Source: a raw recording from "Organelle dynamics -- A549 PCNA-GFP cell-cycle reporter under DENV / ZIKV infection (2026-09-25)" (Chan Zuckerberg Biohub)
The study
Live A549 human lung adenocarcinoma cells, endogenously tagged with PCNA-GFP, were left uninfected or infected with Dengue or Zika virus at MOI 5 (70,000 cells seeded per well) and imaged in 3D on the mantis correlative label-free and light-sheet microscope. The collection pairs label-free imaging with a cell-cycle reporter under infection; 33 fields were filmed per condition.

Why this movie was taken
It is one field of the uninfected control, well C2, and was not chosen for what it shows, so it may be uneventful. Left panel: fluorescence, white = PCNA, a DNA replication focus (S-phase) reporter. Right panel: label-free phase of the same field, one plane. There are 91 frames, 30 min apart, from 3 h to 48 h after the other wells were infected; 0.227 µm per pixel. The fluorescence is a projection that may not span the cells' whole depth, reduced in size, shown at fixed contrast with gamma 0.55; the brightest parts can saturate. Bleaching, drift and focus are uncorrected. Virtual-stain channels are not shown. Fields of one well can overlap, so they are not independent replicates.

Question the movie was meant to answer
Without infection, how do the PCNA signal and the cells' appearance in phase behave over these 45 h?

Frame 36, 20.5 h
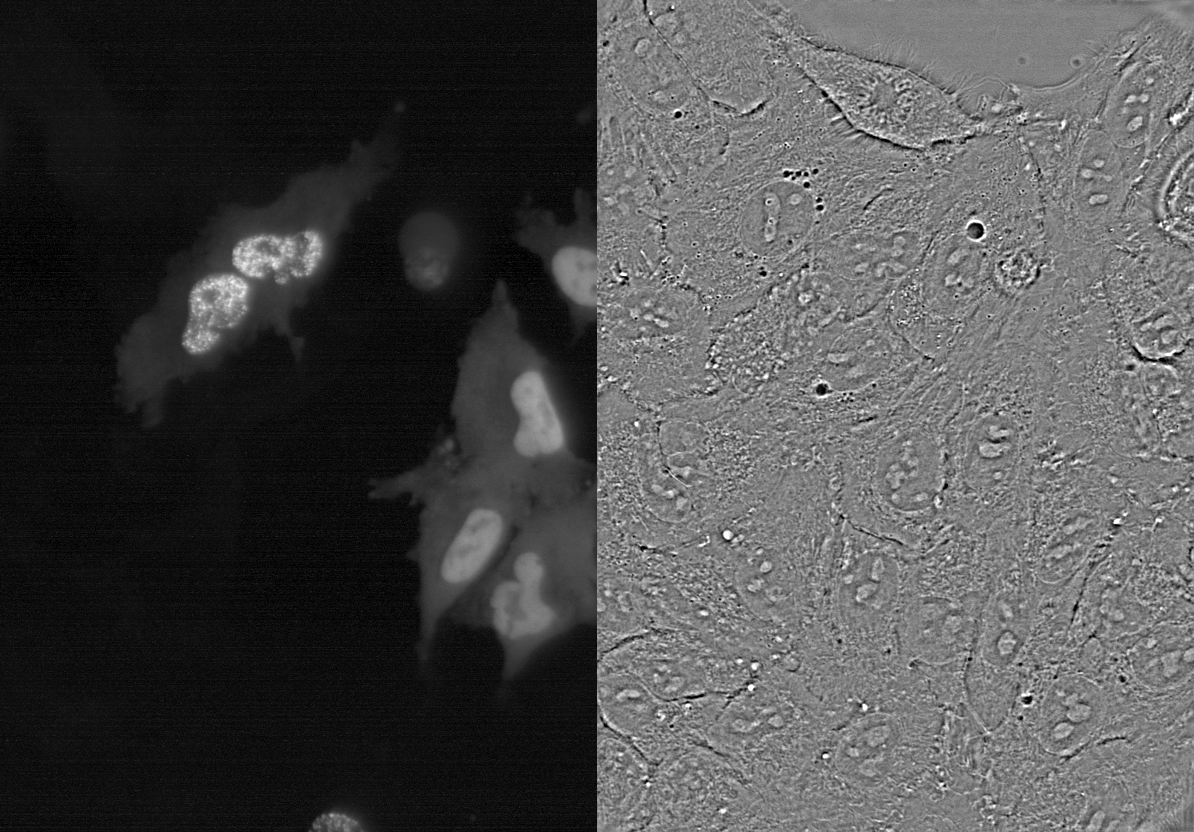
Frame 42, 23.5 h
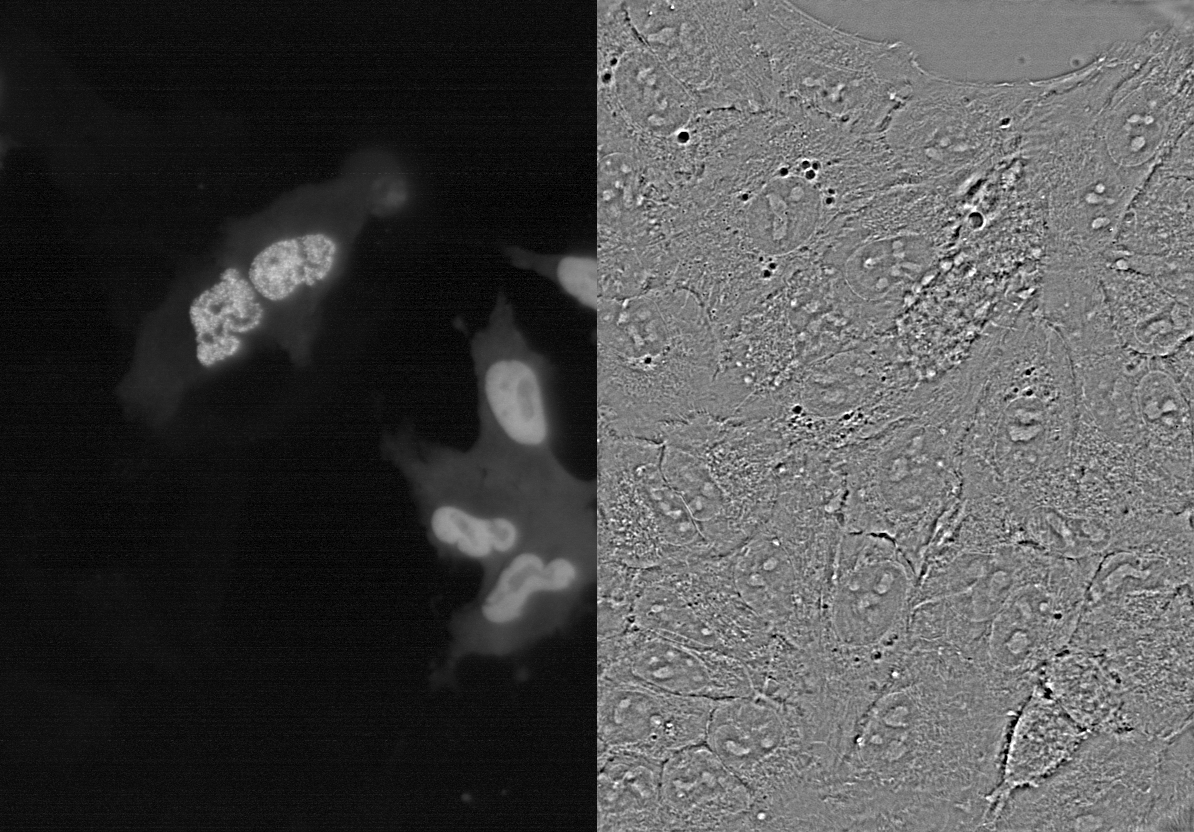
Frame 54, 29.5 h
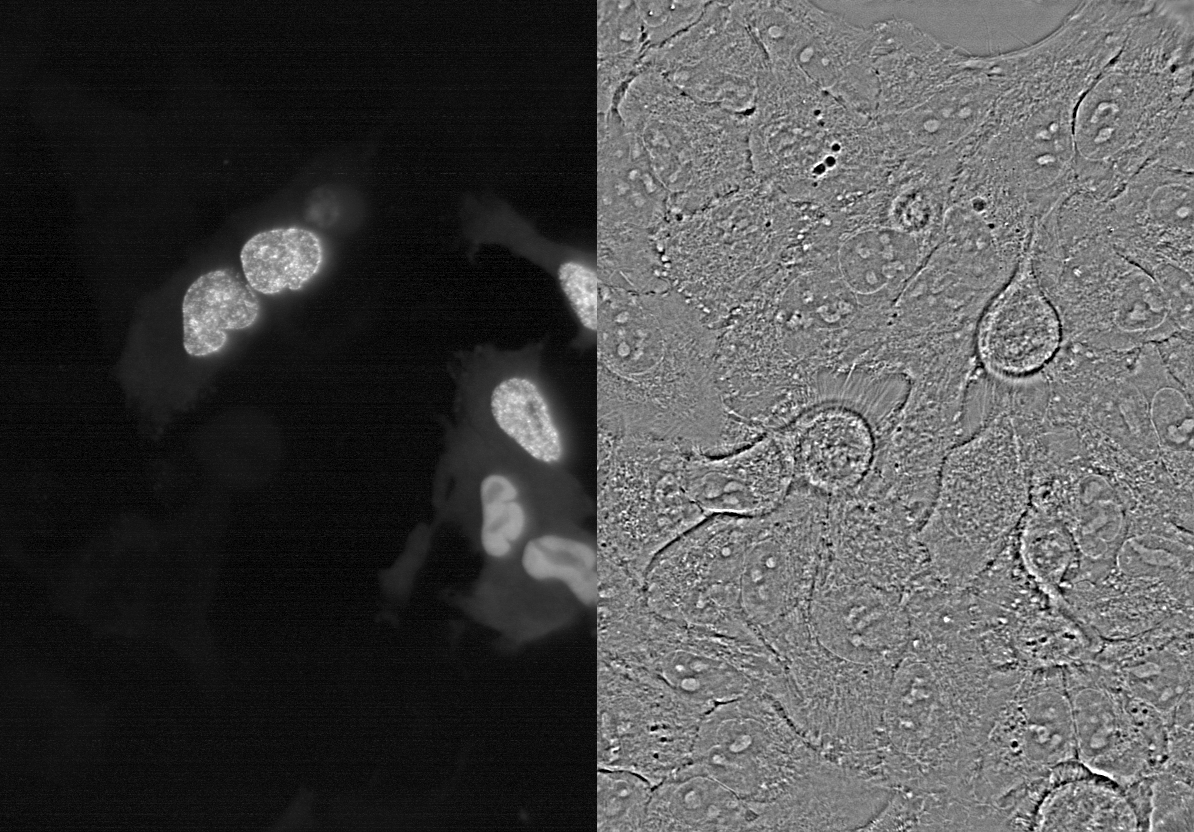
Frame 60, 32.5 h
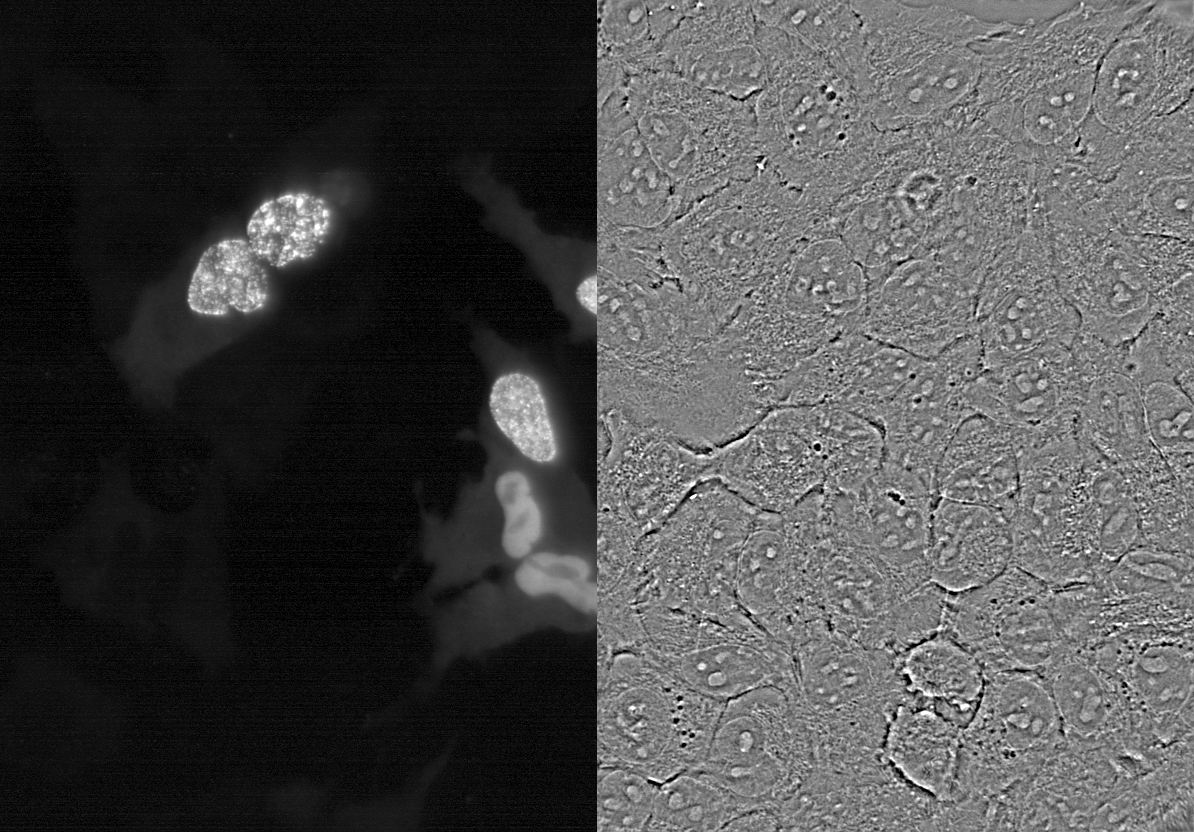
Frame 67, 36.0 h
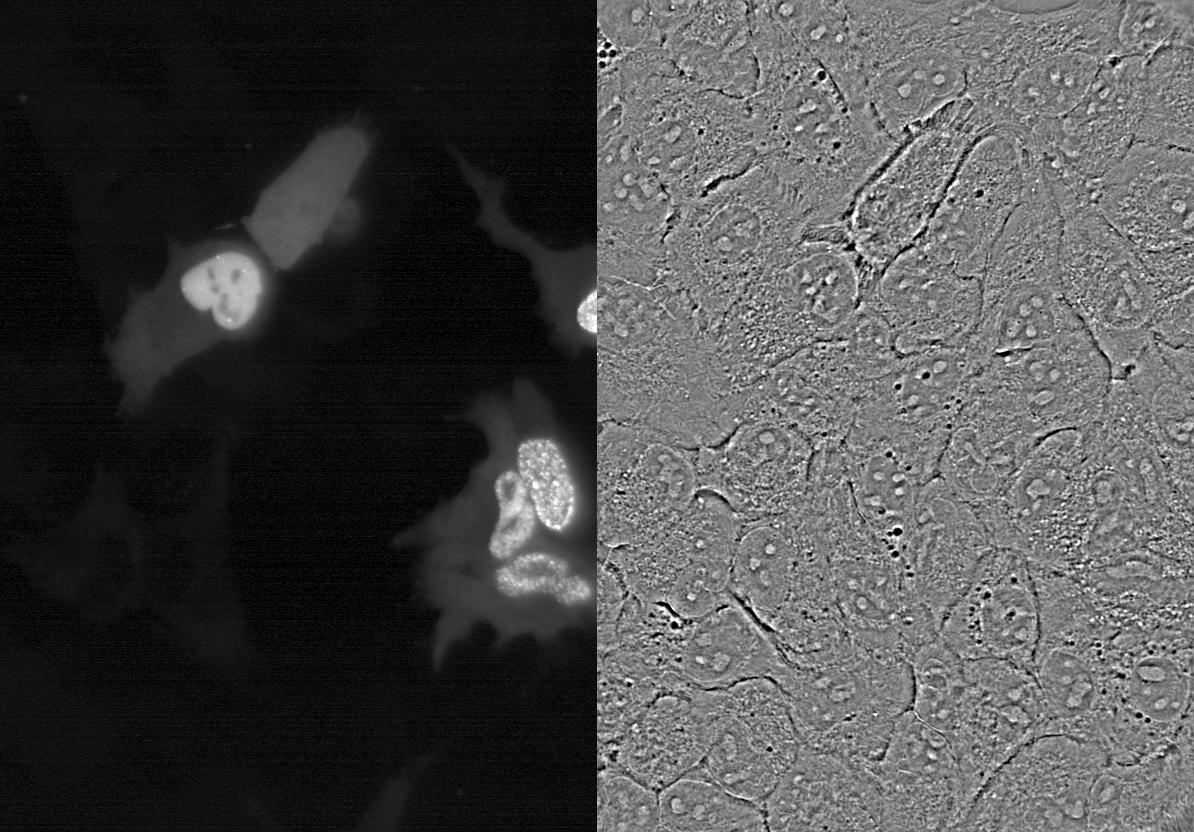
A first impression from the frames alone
S phase is long and nearly constant (about 14 to 16 h), so one cell type combines a very short G1 with a very long S. From the first foci to their dispersal, four nuclei take roughly 14 to 16 h, while their G1 phases range from about 5 to 12 h. In the fastest family S phase fills about two thirds of a 22.5 to 24.5 h cycle. Many cultured human lines are described as having an S phase of about 8 to 10 h. The length may belong to this clone, come from tagging PCNA itself, or reflect mild replication stress from repeated imaging. It matters because it sets the baseline against which viral S-phase delay would be judged.

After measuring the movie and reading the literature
DNA copying takes about 14 hours, usually
In one well of uninfected lung cancer cells, all 16 nuclei seen to start and finish copying their DNA took 12.5 to 16.5 hours, but one other nucleus was still copying after 21 hours, and a long copying phase is already known for several cancer lines.

What this dataset cannot test comes first: why the phase is long. It has no untagged, unimaged or EdU-labelled A549 cells.

A cell preparing to divide copies its DNA in S phase; PCNA gathers into bright dots at the copying sites and spreads evenly again when copying ends. The first reader claimed that four nuclei stay dotted for about 14-16 h, while the gap before copying (G1) varies from 5 to 12 h.

The pixels agree. Texture inside a nucleus is 3-9% outside S and usually 10-43% in S, although one nucleus dips to 8% during S and a few onsets are gradual. The four nuclei are dotted for 14.5, 15.5, 14.5 and 15.5 h. The fastest pair has a 22.5-24.5 h cycle with S taking 63-64%. A pair the reader did not list waits about 16 h in G1, so a very short G1 with a long S describes one of three pairs.

Three further fields of the same well, possibly overlapping, gave twelve more complete S phases. All 16 of 16 last 12.5-16.5 h (mean 14.4, SD 1.1), but only 10 of 16 lie within 14-16 h, 6 of 12 outside the main movie. Two sisters differ by 2 h. One large, indented nucleus in 0355 was still copying after at least 21 h, 1 of 21 nuclei with a dated onset, and a neighbour could not be timed. "Nearly constant" is therefore a tendency.

The length is less odd than supposed. The nearest paper opened, PMC8951228, finds 11.7-13.6 h in untagged HCT116, HeLa and Jurkat against 8.6 h in fibroblasts; our mean cannot be told apart from its HeLa value, 13.6 ± 1.35 h. Against this, PCNA imaging elsewhere gives 7-10 h. A narrow S beside a variable G1 is also published (PMC6423720). What is left as new is a value for this A549 reporter line; none was found in the searches.

S does not lengthen with time in the movie (rho 0.19, p 0.47), but that test uses completed phases and siblings, leaves out the 21 h nucleus, and cannot see an effect present from the start. Tag cost is untested. Projection, gamma and downsizing could move a date by a frame or two, and hidden faint foci would shorten S; they are unlikely to create a 14 h phase, but the raw stacks were not seen.

For judging viral delay, this well gives a median of 14.5 h and a possible long tail. The two infected movies opened gave no fair S measurement.

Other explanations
1) Tag or clone slows replication, ~15-20%. Not testable here. Against, weakly: endogenous mRuby-PCNA in RPE-1 was reported faithful in localisation and expression, not S length; reporters elsewhere coexist with S of 7-10 h. 
2) Mild replication stress from imaging, ~20% as a contributor. HU or aphidicolin lengthens S. S does not rise with onset frame (Spearman 0.19, p 0.47, n=16), but this test is weak: only completed S phases enter, siblings are included, late long ones are cut off, and the >=21 h nucleus (onset 48) is excluded. An effect constant from the start is not excluded. Short G2 was timed in only 2 cells. 
3) S dated wrongly by more than 1-2 h, ~5-10%. EdU was not available. PMC8951228 warns that PCNA dating can be off (7.5 h against 11 h in HeLa), there towards too short. 
4) Abnormal or polyploid nucleus, for the >=21 h case only, ~50%: large, indented, appearing after an apparently unusual division seen on a contact sheet. DNA content and lineage not measured. 
5) Completed-only bias: present; Kaplan-Meier with 5 unfinished nuclei leaves the median at 14.5 h. Nuclei that left the field or had merged tracks were not counted. 
6) Projection, gamma or downsizing: foci outside the projected depth or too faint could delay the apparent onset or hide the end, shortening S; blur and saturation merge late foci but do not make diffuse nuclei punctate. They could shift dates by a frame or two, not turn 8 h into 14 h (inference; the raw stack was not seen).

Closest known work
Nearest: PMC8951228 (passages read): dual EdU-BrdU in untagged lines; S = 11.7 h HCT116, 13.6 h HeLa, 12.7 h Jurkat against 8.6 h BJ fibroblasts; says cancer lines have prolonged S and mentions truncated G1. Same: long S in cancer lines. Differs: no A549, populations not single cells. Left as new: only a single-cell value for A549 PCNA-GFP and one >=21 h nucleus. 
PMC6423720 (passages read): PCNA-mCherry single cells; S 7.6-10.1 h, narrowest distribution, G1 and G2 variable. Same: narrow S against variable G1. Differs: RPE, U2OS, H9, shorter S. 
PMC5077699 (passages read): MCF10A with PCNA-mCherry, S 9 h (CV 0.28), G1 4 h, G2 5 h. Differs: shorter, looser S. 
PMC3447815 (passages read): HeLa PCNA chromobody, synchronised, S 7.2 h, G2 2.2 h; HU at least doubles S. 
PMC5464964 (passages read): endogenous mRuby-PCNA RPE-1 as all-in-one reporter. 
No A549 single-cell S length found in the searches made (also 22).

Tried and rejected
First tracking run returned nothing and was rewritten. Automatic intervals from merged, swapped or field-leaving tracks were not used as complete S phases (main track 19 after frame 70, whose end was read by eye; other2 tracks 19, 23, 42, 44; other3 tracks 14, 15, 16, 17, 28). other3 track 17's end at 78 is a jump to another nucleus and track 28 has no observed onset. Automatic end of the upper bottom sister in 0133 (frame 33) was wrong; by eye 37. Infected movies not used: foci weaken and dead debris is also textured. A rise of S with imaging time was not found, but the test is weak. Not run: dependence of S on G1; EdU timing; untagged or less-imaged cells; remaining control fields.

